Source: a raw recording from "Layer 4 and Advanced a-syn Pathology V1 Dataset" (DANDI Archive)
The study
Alpha-synuclein preformed fibrils, which seed Lewy-like aggregates, were injected into mouse primary visual cortex (V1), and neuronal calcium was imaged there in vivo: in layer 4 (Scnn1a-Cre:GCaMP8s mice, 3-6 months after injection) and at an advanced stage (Thy1-jRGECO1a mice, 11-13 months). The files do not say whether this mouse got fibrils or was a control.

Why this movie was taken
It is one of many runs collected to follow V1 activity, here a spontaneous run 12 months after injection; no stimulus is listed. Live two-photon imaging of jRGECO1a, a red calcium indicator in excitatory neurons that brightens when they fire; it does not label aggregates. Left: fluorescence, fixed contrast. Right: same field, dF/F above each pixel's 30th percentile in this clip, 0% (black) to +36% (white); fine speckle is noise, embossed edges are tissue motion. Clip 0-59.6 s, 150 frames, an excerpt (raw frames 931-1530 of 3000, 10 Hz, 4 averaged per frame), rigidly aligned and smoothed in time and space, so brief events are blurred. Bleaching not corrected. Scale not recorded; the view may be rotated or mirrored.

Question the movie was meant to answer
What spontaneous calcium activity, if any, do excitatory neurons in this field show over the minute, and where and when?

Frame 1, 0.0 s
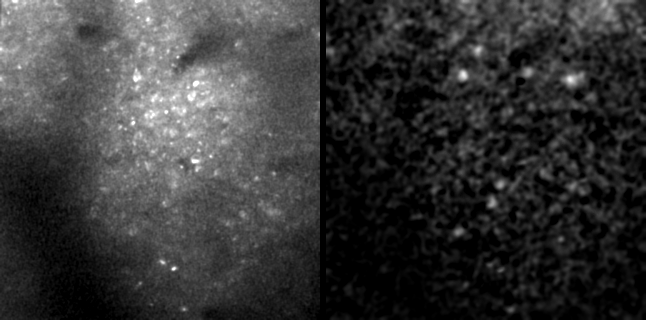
This is a patch of mouse visual cortex, where excitatory neurons are embedded in a neuropil of dendrites, axons and synapses. When such a neuron fires, voltage-gated channels admit calcium, which binds jRGECO1a and brightens it; pumps and buffers then clear the calcium. In other V1 recordings this indicator's signal halves within about 0.1-0.4 s after a response (PMC6181368, PMC4846379), so with the smoothing used here a rise lasting much over a second implies continued spiking. With no stimulus listed, firing should reflect recurrent cortical input, thalamic drive and behavioural state. The run asks which cells fire, how often and how synchronously. In other mice, fibril seeding damaged cortical spines (PMC5412764) and raised spontaneous activity in somatosensory cortex (PMC8643497), but this animal's treatment is unknown and aggregates are unlabelled.

At the start, activity is sparse. About seven compact, probably somatic spots rise above their own baselines: four near the elongated dark gap, probably a vessel or its shadow, and three scattered deeper into the field. A faint diffuse rise at one edge may be neuropil activity, although tissue motion or early bleaching could contribute. Most of the densely labelled central cells are quiet, and two of the brightest bodies, set apart from that cluster, show no clear rise. Their brightness may reflect heavy expression, lysosomal indicator accumulation or age-related lipofuscin rather than firing. Silence in the heavily shadowed region cannot be judged, because too little signal comes from it.

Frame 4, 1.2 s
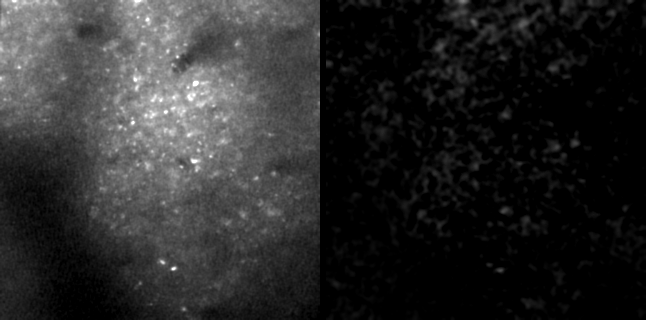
One neuron beside the central cluster completes a brief firing episode. Its jRGECO1a signal is already raised at 0.0 s, peaks at about 0.4 s, weakens by 0.8 s and is near baseline by 1.2 s, and its body visibly dims in the raw fluorescence. A spike or short burst probably let calcium in, and pumps and buffers then cleared it; temporal smoothing hides the true onset and spike number.

Across the vessel-like gap, one cell fades while its close neighbour is relatively brighter at 0.8 s, then also fades. A weaker cell in the cluster rises around 0.4-0.8 s. These offset time courses suggest sparse firing by individual cells rather than a synchronous burst.

The three deeper spots noted at the start largely vanish by 0.4 s, so they are less secure as events than I implied. The field-wide decline could be waning neuropil activity, but early bleaching, focal drift or noisier smoothing at the clip's start could also explain it.

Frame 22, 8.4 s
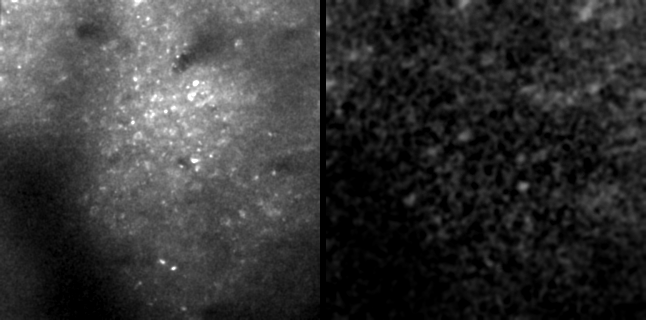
One neuron just beyond the central cluster, near its bright neighbour beside the small dark gap, fires in separate episodes. Its jRGECO1a signal jumps to nearly 40% at 2.0 s, is fading by 2.4 s, is near baseline from about 3 to 6 s, and returns at the same place, weaker, at 8.0-8.4 s. Its resting fluorescence is weak, so an active cell need not be among the brightest bodies. Calcium was probably cleared between two short bursts.

Other neurons fire in between. A cell in the central cluster builds from 3.6 s to about 25% at 4.4 s and is gone by 5.2 s, too persistent for noise. At 6.4-6.8 s two cells beside the vessel-like gap, one on each side, rise together with a small diffuse rise; the one at the cluster's edge also fired at 0.4 s. This hints that some input is shared, although most firing is still staggered.

By 8.4 s a diffuse rise covers much of the field, strongest beyond the cluster on the vessel side, where a band brightens. Shared synaptic input could raise neuropil calcium this way. The streaky texture suggests some tissue movement, but the in-plane displacement is only a fraction of a cell's width. Because the diffuse signal has recovered, steady bleaching alone cannot explain its earlier decline.

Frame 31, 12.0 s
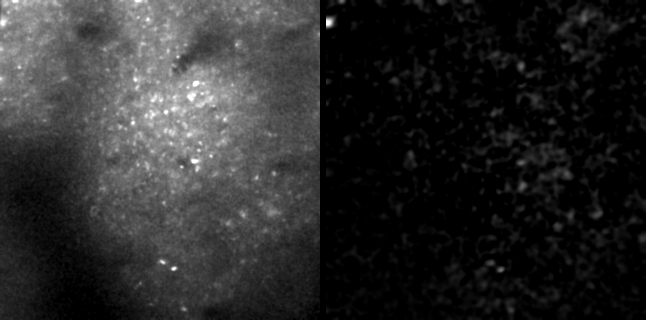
Neurons fire first together and then one after another as a wave of neuropil signal peaks and passes. At 8.8 s, when the diffuse signal is at its highest so far, three well-separated cells are raised: one at the shadow's rim beside a ring-shaped body, one beyond the cluster toward the two bright deep bodies, and one in the band beyond the vessel-like gap. The first two reach about 30% and are nearly back to baseline by 10.0 s, as is the third by 10.4 s. Shared synaptic input probably brought these few cells past threshold.

As the wave wanes, firing becomes staggered. A cell in the diffuse bright patch further from the vessel is strongest at 9.6 s and fades over the next one to two seconds, while another, just across the gap, appears at 10.4 s, stays bright at 10.8 s and is nearly gone by 12.0 s. With no clear spread between neighbours, these later cells probably follow their own synaptic input.

The diffuse signal drops by 10.4 s, mostly on the vessel side. Waning neuropil input could do this; a slight joint brightening of the two deep bodies at 12.0 s leaves room for a small tissue shift. The bright body at the field's border lights up at a fixed place, so it may be a neuron firing or tissue at the edge.

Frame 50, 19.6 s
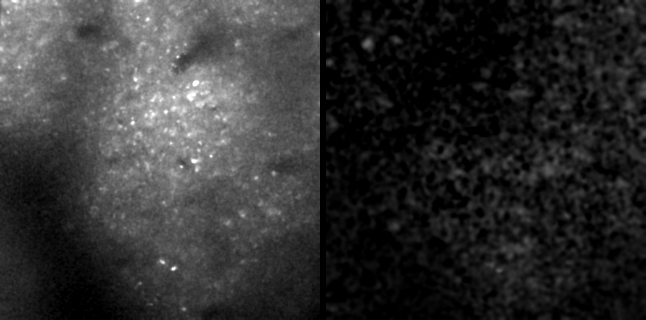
Two neurons fire in repeated short episodes, and the cortex between them is almost quiet. The cell just beyond the cluster, apparently the one that fired at 2.0 and 8.4 s, is weakly raised at 11.6-12.0 s, indistinct at 13.2 s, clear at 14.4 s and gone by 16.0 s. A second, on the near side of the vessel-like gap, rises at 12.8 s and again at 17.2 s, with baseline levels between. Each probably receives intermittent input, and calcium is pumped out between bursts.

Both episodes beside the gap have company. At 12.8 s a cell at the cluster's edge by the gap reaches about 25% as the diffuse signal rises modestly, and at 17.2 s a different neighbour rises weakly. Local shared drive could link them, but two joint rises with different partners cannot establish it.

At 16.0 s almost nothing rises anywhere. The diffuse signal favours the field beyond the cluster at 13.2 s, the vessel side at 17.2 s, then the far and deeper field at 19.6 s. Regional neuropil input could shift this way. A slight tissue tilt could too, but the ring-shaped body beside the shadow remains visible throughout and the cells hold their positions, so there is no clear sign of a focal change.

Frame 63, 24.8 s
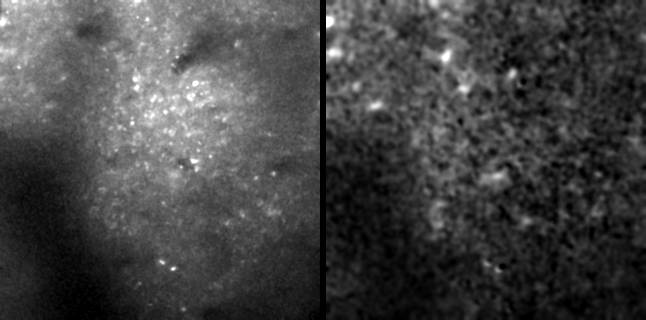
One neuron at the edge of the central cluster, near the vessel-like gap, fires its strongest burst so far. This is the cell that fired at 0.4 and 6.8 s. Its jRGECO1a signal is at baseline at 22.8 s, about 20% at 23.2 s and about 40% at 23.6-24.0 s, and the body itself brightens in the raw fluorescence. The rest of the cortex is almost silent, so this is probably a private burst in which successive spikes add calcium faster than pumps remove it. By 24.8 s that spot has largely faded, which fits rapid clearance.

Earlier, a neuron beyond the cluster flashes at 20.0-20.4 s, near the top of a modest, broad diffuse rise. It lies a few cell widths from the one that fired at 2.0, 8.4 and 14.4 s and is a different cell. Another at the cluster's edge is raised at 21.2 s and gone by 22.4 s.

At 24.8 s the neuropil and several scattered, compact spots rise together. Shared synaptic drive probably does this. The tissue also shifts by a fraction of a cell body, with paired bright and dark edges on the deep bodies, so movement may exaggerate the rise.

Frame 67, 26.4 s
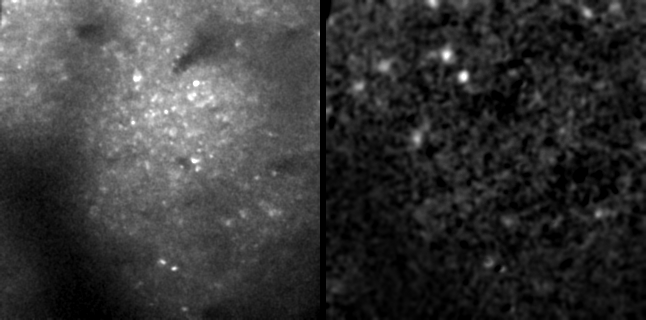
Several excitatory neurons fire within about a second of each other, much the largest coactive episode so far, while the neuropil brightens around them. Two cells near the vessel-like gap and one on the far side of the shadowed band reach the top of the dF/F scale by 25.2 s, and one in the outer bright patch rises with them. Others follow at 25.6 s, within the central cluster and beyond it. About a quarter of the cells seen to be active anywhere in the clip are raised at 25.6 s, more than independent firing would be expected to give.

The neurons are not in lockstep. Of two adjacent bodies at the cluster's edge, one peaks at 25.2-25.6 s and fades as the other, the cell that burst at 24.0 s, rises again and stays bright at 26.4 s. The diffuse signal is under half its peak by 26.4 s while a few somata remain raised, probably because they keep spiking. Shared synaptic input probably recruited these cells.

The largest tissue shift so far, still under a cell body's width, accompanies the episode and could reflect animal movement. In other work, arousal first depolarises and then hyperpolarises V1 (PMC5883328), and running barely affects most excitatory cells in darkness (PMC5030095); behaviour is not shown here.

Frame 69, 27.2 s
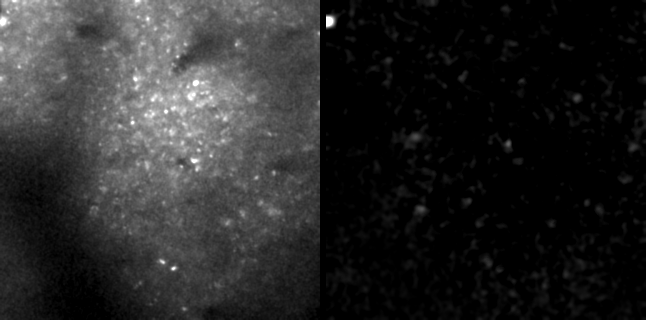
The coactive episode ends, and the neurons that took part return toward baseline within about a second as their bursts stop and calcium is pumped out. The two cells near the vessel-like gap are still strong at 26.4 s, weak at 26.8 s and almost lost by 27.2 s, and the one that had brightened in raw fluorescence dims there too. A neuron or small group at the shadow-side rim of the central cluster fades more slowly and leaves a faint trace, perhaps from a later or longer burst.

By 27.2 s most of the cortex is at or below its own baseline level, one of the quietest moments so far. Shared input has probably lapsed after the episode; a small focal change could also lower the diffuse signal, but fine cellular detail is as sharp as before. The body cut off by the field's border is very bright in both views. It brightens by about half at a fixed place while the displacement there is negligible, so firing is at least as likely as tissue sliding into view. The few faint spots elsewhere are too weak to call.

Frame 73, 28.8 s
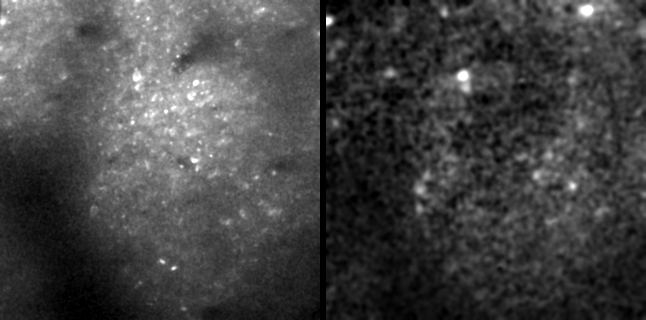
The cortex stays almost silent until 28.0 s, then a new coactive episode begins. The diffuse signal rises first on the side away from the shadow at 28.4 s and covers most of the field by 28.8 s, least in the central cluster. At 28.8 s two well-separated neurons, one at the cluster's edge on the vessel side and one near the field's border, jump to the top of the dF/F scale and visibly brighten in raw fluorescence, so bursts of spikes are likely. A weaker body adjoins the first, and two or more cells beyond the cluster rise modestly. Shared synaptic input probably excites the neuropil and pushes only a few cells past threshold.

Through the quiet period, the ring-shaped body beside the shadow keeps a faint, steady signal, which looks more like a focal shift than calcium decay. The border body also stays bright, then shrinks as the diffuse signal returns, so tissue movement may contribute to both the silence and the recovery.

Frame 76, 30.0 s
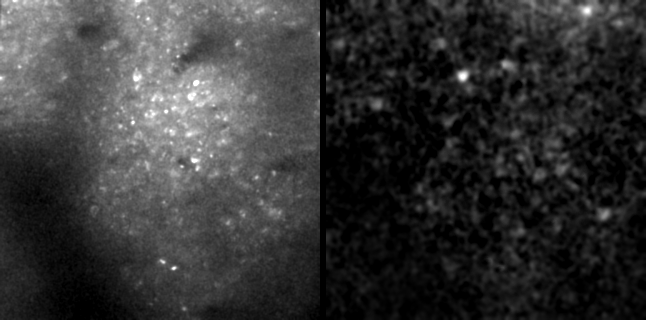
The second coactive episode peaks at 29.2 s and then breaks up cell by cell, so the neurons share a window of excitation but not exact spike timing. At the cluster's edge, the weaker body beside the strongly firing neuron peaks at 29.2 s and is nearly gone by 30.0 s, while its partner stays bright. Beyond the cluster, one neuron is strongest at 28.8 s and a neighbour peaks at about 40% at 29.2 s. The slower decay of the cluster-edge and border neurons probably reflects longer bursts.

The neuropil signal also peaks at 29.2 s and falls by more than half by 30.0 s, about four seconds after the previous peak, consistent with another brief wave of shared input. Beside the shadow, a neuron adjoining the ring-shaped body gives one of the strongest responses: it is near baseline at 28.4 s, reaches about 50% at 29.2 s and has mostly faded by 30.0 s. That compact rise and fall is calcium, unlike the steady glow of the ring itself, for which a focal shift remains possible. Weaker late spots appear at 29.6 s and persist, but the one at the gap's tip could be edge motion.

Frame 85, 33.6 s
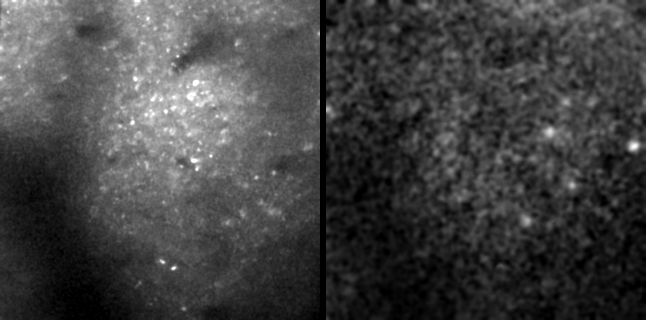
The strongly firing neuron at the cluster's edge fires again: its jRGECO1a signal falls to about half by 30.4 s, returns to the top of the dF/F scale at 31.2-31.6 s, is moderate at 32.0 s and nearly gone by 32.4 s. Its body dims in raw fluorescence by 33.6 s. A second burst probably added calcium before clearance finished, so repeated bursts may explain part of its slow decay.

This second burst belongs to a smaller joint episode. A cell on the cluster's far side is raised at 31.2 s and peaks at 31.6 s; a cell at the shadow-side rim and one in the outer field peak at 32.0 s at 30-36%. All are fading by 32.4 s. The diffuse signal rises only modestly, about a third as much as at 29.2 s, so a few cells can be recruited with little visible neuropil activity. The field is almost silent at 32.8 s.

By 33.6 s the neuropil has risen broadly, with several different compact spots on the side away from the shadow. One, near the field's border but fully inside it, rises from baseline at 32.8 s to about 35%, and its body brightens without moving, so it is firing. Shared input is probably returning.

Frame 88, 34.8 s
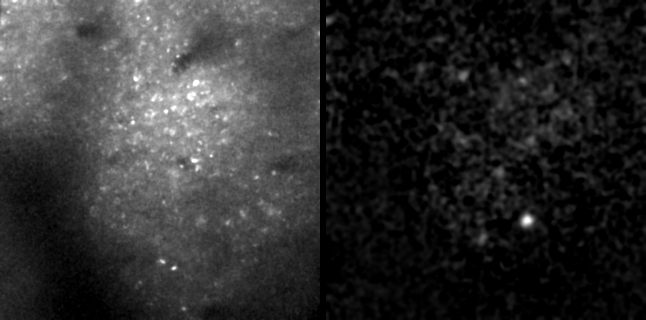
One neuron beyond the central cluster, toward the two bright deep bodies, keeps firing while the network around it goes quiet. Its jRGECO1a signal is modest at 33.6 s, reaches the top of the dF/F scale by 34.0 s and is still at its maximum at 34.8 s, when its otherwise inconspicuous body stands out in raw fluorescence. It also fired in the wave at 8.8 s. Because the indicator fades in a fraction of a second, a sustained train of spikes must be replenishing the calcium. Focal drift is a weak explanation because the signal is so local.

The third broad neuropil rise since 25 s ends without the strong multi-cell recruitment of the previous two: it holds through 34.0 s, weakens at 34.4 s and is almost gone by 34.8 s. The neuron at the cluster's edge away from the shadow peaks at 34.0 s and is lost by 34.8 s, while one nearer the active cell fades sooner. Weaker spots flanking the vessel-like gap appear at 34.0 s, then mostly fade, so recruitment is staggered. The neuron near the field's border loses its signal between 33.6 and 34.4 s in both views without moving, as expected when calcium is cleared.

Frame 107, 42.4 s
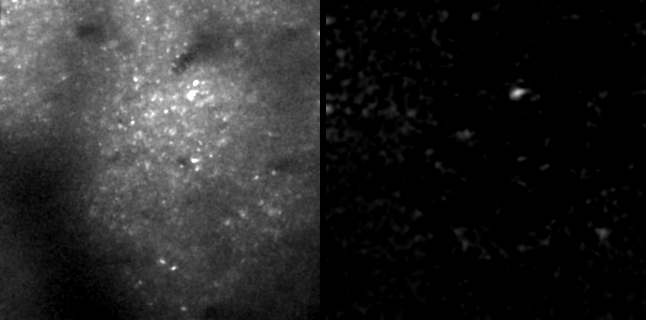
Small groups of neurons keep firing in turn, sometimes with only weak neuropil waves around them. The sustained burst beyond the cluster has ended by 36.0 s, while the cluster-edge neuron that fired at 24.0, 26.4, 29 and 31 s gives one more, smaller burst at 34.8-36.4 s, alone. Near 37.2 s a modest diffuse rise accompanies strong firing in three well-separated neurons: one beside the gap and one at the cluster's edge away from the shadow reach the top of the dF/F scale at 37.2 s, and a third, beyond that edge, follows at 37.6 s. Several weaker cells join, and by 38.4 s most calcium has been cleared.

A second diffuse rise, somewhat larger, peaks at 39.2 s with one cluster neuron at nearly 30%. Four or more other cells rise at 40.4-40.8 s as it wanes. Neuropil input and somatic firing therefore tend to go together, but the size of one does not predict the size of the other.

At 42.0-42.4 s a very bright central body flares as most of the cortex falls below baseline. The rise is a crescent along one body, with no dark counterpart and no matching tissue displacement; it builds over about 0.8 s and is fading by 42.8 s. A private burst is the likelier explanation, although a local focal change cannot be excluded.

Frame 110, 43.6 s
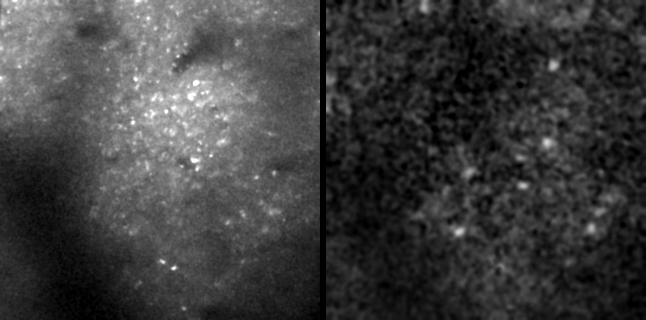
Another wave of shared excitation probably starts, bringing scattered neurons out of near-silence one after another. Most of the cortex is at or below baseline until 42.8 s, when two spots, one just beyond the central cluster and one deeper on the shadow side, are barely raised. Both are clear by 43.2 s. A neuron at the cluster's edge away from the shadow also rises at 43.2 s and strengthens by 43.6 s, when its body stands out in raw fluorescence. A shadow-side rim cell strengthens too, and a cell near the outer bright patch becomes distinct last. The neuropil brightens alongside them, least around the gap, so shared input probably recruits these cells at different times. Their moderate signals suggest smaller bursts than in the earlier strong waves.

The bright central body loses about half its signal by 42.8 s and the rest by 43.2 s, while its neighbours keep their places and outlines. That smooth fade is what calcium clearance after a burst would give, and it is not what a field-wide shift would give, so recovery from movement need not explain the diffuse rise.

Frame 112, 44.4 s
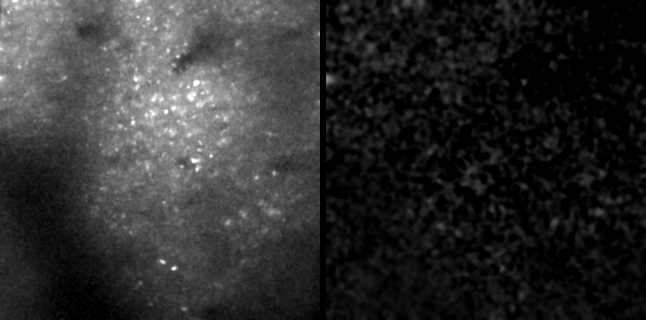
This wave of shared excitation ends, and the neurons it recruited one after another return to baseline almost together. At 44.0 s the cells at the cluster's edge, beyond the cluster and on the deeper shadow side have all dimmed but keep a trace at the same places. The cell near the outer bright patch, the last to become distinct, holds its signal best, as a later burst would predict. By 44.4 s none stands out clearly, and the cluster-edge body has lost its prominence in raw fluorescence. Such fast decay probably means small bursts, with little calcium to pump out.

The neuropil fades in step, so the shared input has probably lapsed. It falls furthest on the far side of the vessel-like gap, where a slight tissue tilt could add to the drop. The deep bodies and cluster outlines stay sharp, however, so a large focal shift is unlikely. The persistent border spot is probably tissue at the edge.

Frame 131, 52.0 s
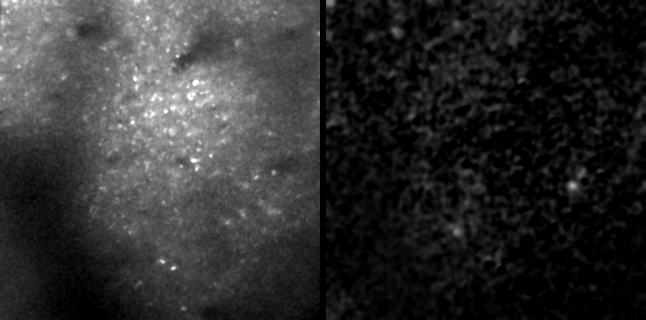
Between waves, the cortex mostly fires through individual neurons. In the central cluster, one neuron is strongly raised at 45.6-46.0 s and its body brightens in raw fluorescence. By 46.8 s it has weakened while an adjacent body becomes brighter, and neither stands out at 48.0 s. These neighbours probably fire offset bursts. Several weaker, scattered cells are raised at 46.8 s with almost no diffuse signal, so somatic firing again does not require a visible neuropil wave.

Different cells follow, including two on the side away from the shadow at 48.0 s. At 50.0-50.4 s a neuron beside the small dark gap at the cluster's deep end reaches about 35%, and as it fades another, beside the small round dark patch across the field, reaches nearly 40% at 50.4-50.8 s and appears in raw fluorescence. The second has lost most of its signal by 52.0 s, while a cell near the outer bright patch strengthens and another, deeper on the shadow side, persists.

The diffuse signal favours the shadow side at 45.6 s, then the opposite side at 48.0 s. Regional input could shift this way, but tissue tilt could too; paired edges on the deep bodies at 50.8 s confirm some motion.

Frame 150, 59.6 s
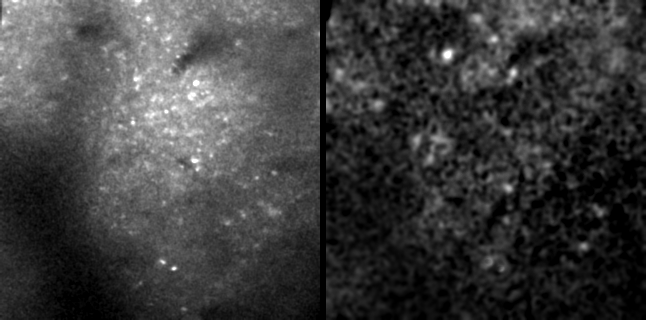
The cortex ends the minute as it has run throughout: private bursts, interrupted by brief shared recruitment. At 52.4-53.2 s, as a diffuse rise peaks, a neuron at the field's border away from the shadow gives the largest rise of the clip, nearly 70%. Its body lights up and fades in place, so this is probably firing. By 54.4 s a single neuron on the side of the cluster away from the shadow fires in near-silence and holds its signal at 54.8 s. From 55.2 to 56.0 s several neurons across the cluster and toward that side are raised together while the surrounding neuropil brightens, including the often-active cell at the cluster's edge by the gap, so shared input probably returned. By 57.2 s this has collapsed, leaving a strong burst at the cluster's shadow-side rim. At 58.4 s another neuron, among the cluster's brightest bodies, fires and brightens in raw fluorescence.

At 59.6 s a neuron on the near side of the vessel-like gap, one that led the 25.2 s episode, is strongly raised, having climbed since 58.8 s. The neuropil and several other cells rise with it, so another joint episode may be starting. I would not count it firmly: the deep bodies show ring-like edges, smoothing is noisier at the clip's end, and the fall is not recorded. None of this reveals whether alpha-synuclein altered the activity.

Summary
Excitatory neurons in this patch of visual cortex fire sparsely within a neuropil of shared inputs. Spikes admit calcium, jRGECO1a brightens, and clearance usually returns a cell to baseline within one or two seconds. Because the indicator itself fades faster than that, longer signals, as at 34.0-34.8 s, mean continued spiking.

Until about 24 s, mostly individual neurons fired in staggered bursts, although three fired together as the neuropil rose at 8.8 s, and one cell burst strongly at 23.6-24.0 s in near-silence. From 25 s, several neurons repeatedly became active within about a second of each other as the neuropil brightened, most strongly near 25.2 and 29.2 s, then more weakly near 33.6, 37.2, 39.2 and 43.6 s. Some cells reached the top of the dF/F scale while most stayed quiet, and their rises and decays were offset. Shared synaptic input probably opened brief windows in which a few cells crossed threshold.

Near-silence separated some of these episodes, as at 27.2 and 42.4 s, when only isolated bodies were raised. Mostly private bursts followed, with joint rises near 52.8 and 55.6 s. Tissue movement was small, under one cell body, and largest at 24-26 s.

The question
The movie answers it largely. Spontaneous activity is present: sparse, brief somatic transients scattered around the central cluster, beside the vessel-like gap and beyond the cluster, many grouped into short coactive episodes. The best evidence is at 2.0, 23.6-24.0, 25.2-26.4, 28.8-29.2, 31.2, 34.0-34.8, 37.2, 50.4-50.8 and 52.8 s, where compact signals are strong and several bodies also brighten in raw fluorescence.

The diffuse waves are probably neuropil activity. The number of active somata, measured against their own surroundings, follows the diffuse signal (correlation 0.77; at most 0.29 when the two are shifted in time), and 15 of 64 tracked cells were active at 25.6 s, above the 10 expected at the upper limit of independent firing. The diffuse signal does not follow in-plane displacement, fine detail is not lost at its peaks, and there is no net fading over the minute. A small focal contribution cannot be excluded. Spike counts, exact onsets and activity in the shadowed region cannot be recovered. With treatment and behaviour unknown, nothing can be attributed to alpha-synuclein.

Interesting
1. Diffuse rises recurred every two to four and a half seconds between 25 and 44 s, but without a reliable rhythm. They could reflect slow network or arousal fluctuations. Other runs of the dataset, including one from this mouse, also show somatic firing rising with the diffuse signal. I am fairly confident of the coupling, less so of its cause. Test across the full run with pupil and locomotion recordings, plus a calcium-independent reference fluorophore.

2. One neuron at the cluster's edge was active at 0.4, 6.8, 24.0, 26.4, 29-31.6, 35.6 and 55.6 s, joining shared episodes but also firing alone, most strongly at 24.0 s. Stronger input or higher excitability could explain this. I am fairly sure of its recurrence, but unsure that it is preferentially recruited, since a few other cells recurred about as often. Test by tracking cells across runs against shuffled event times.

3. The two bright deep bodies stayed bright, changing mainly as edges or rings during movement. They may contain lipofuscin or accumulated indicator, which jRGECO1a is known to leave in lysosomes (PMC4846379, PMC6181368), or be cells that did not fire. I am fairly sure they lack clear transients, but not why. Test with spectral imaging, visual stimulation and matched histology.

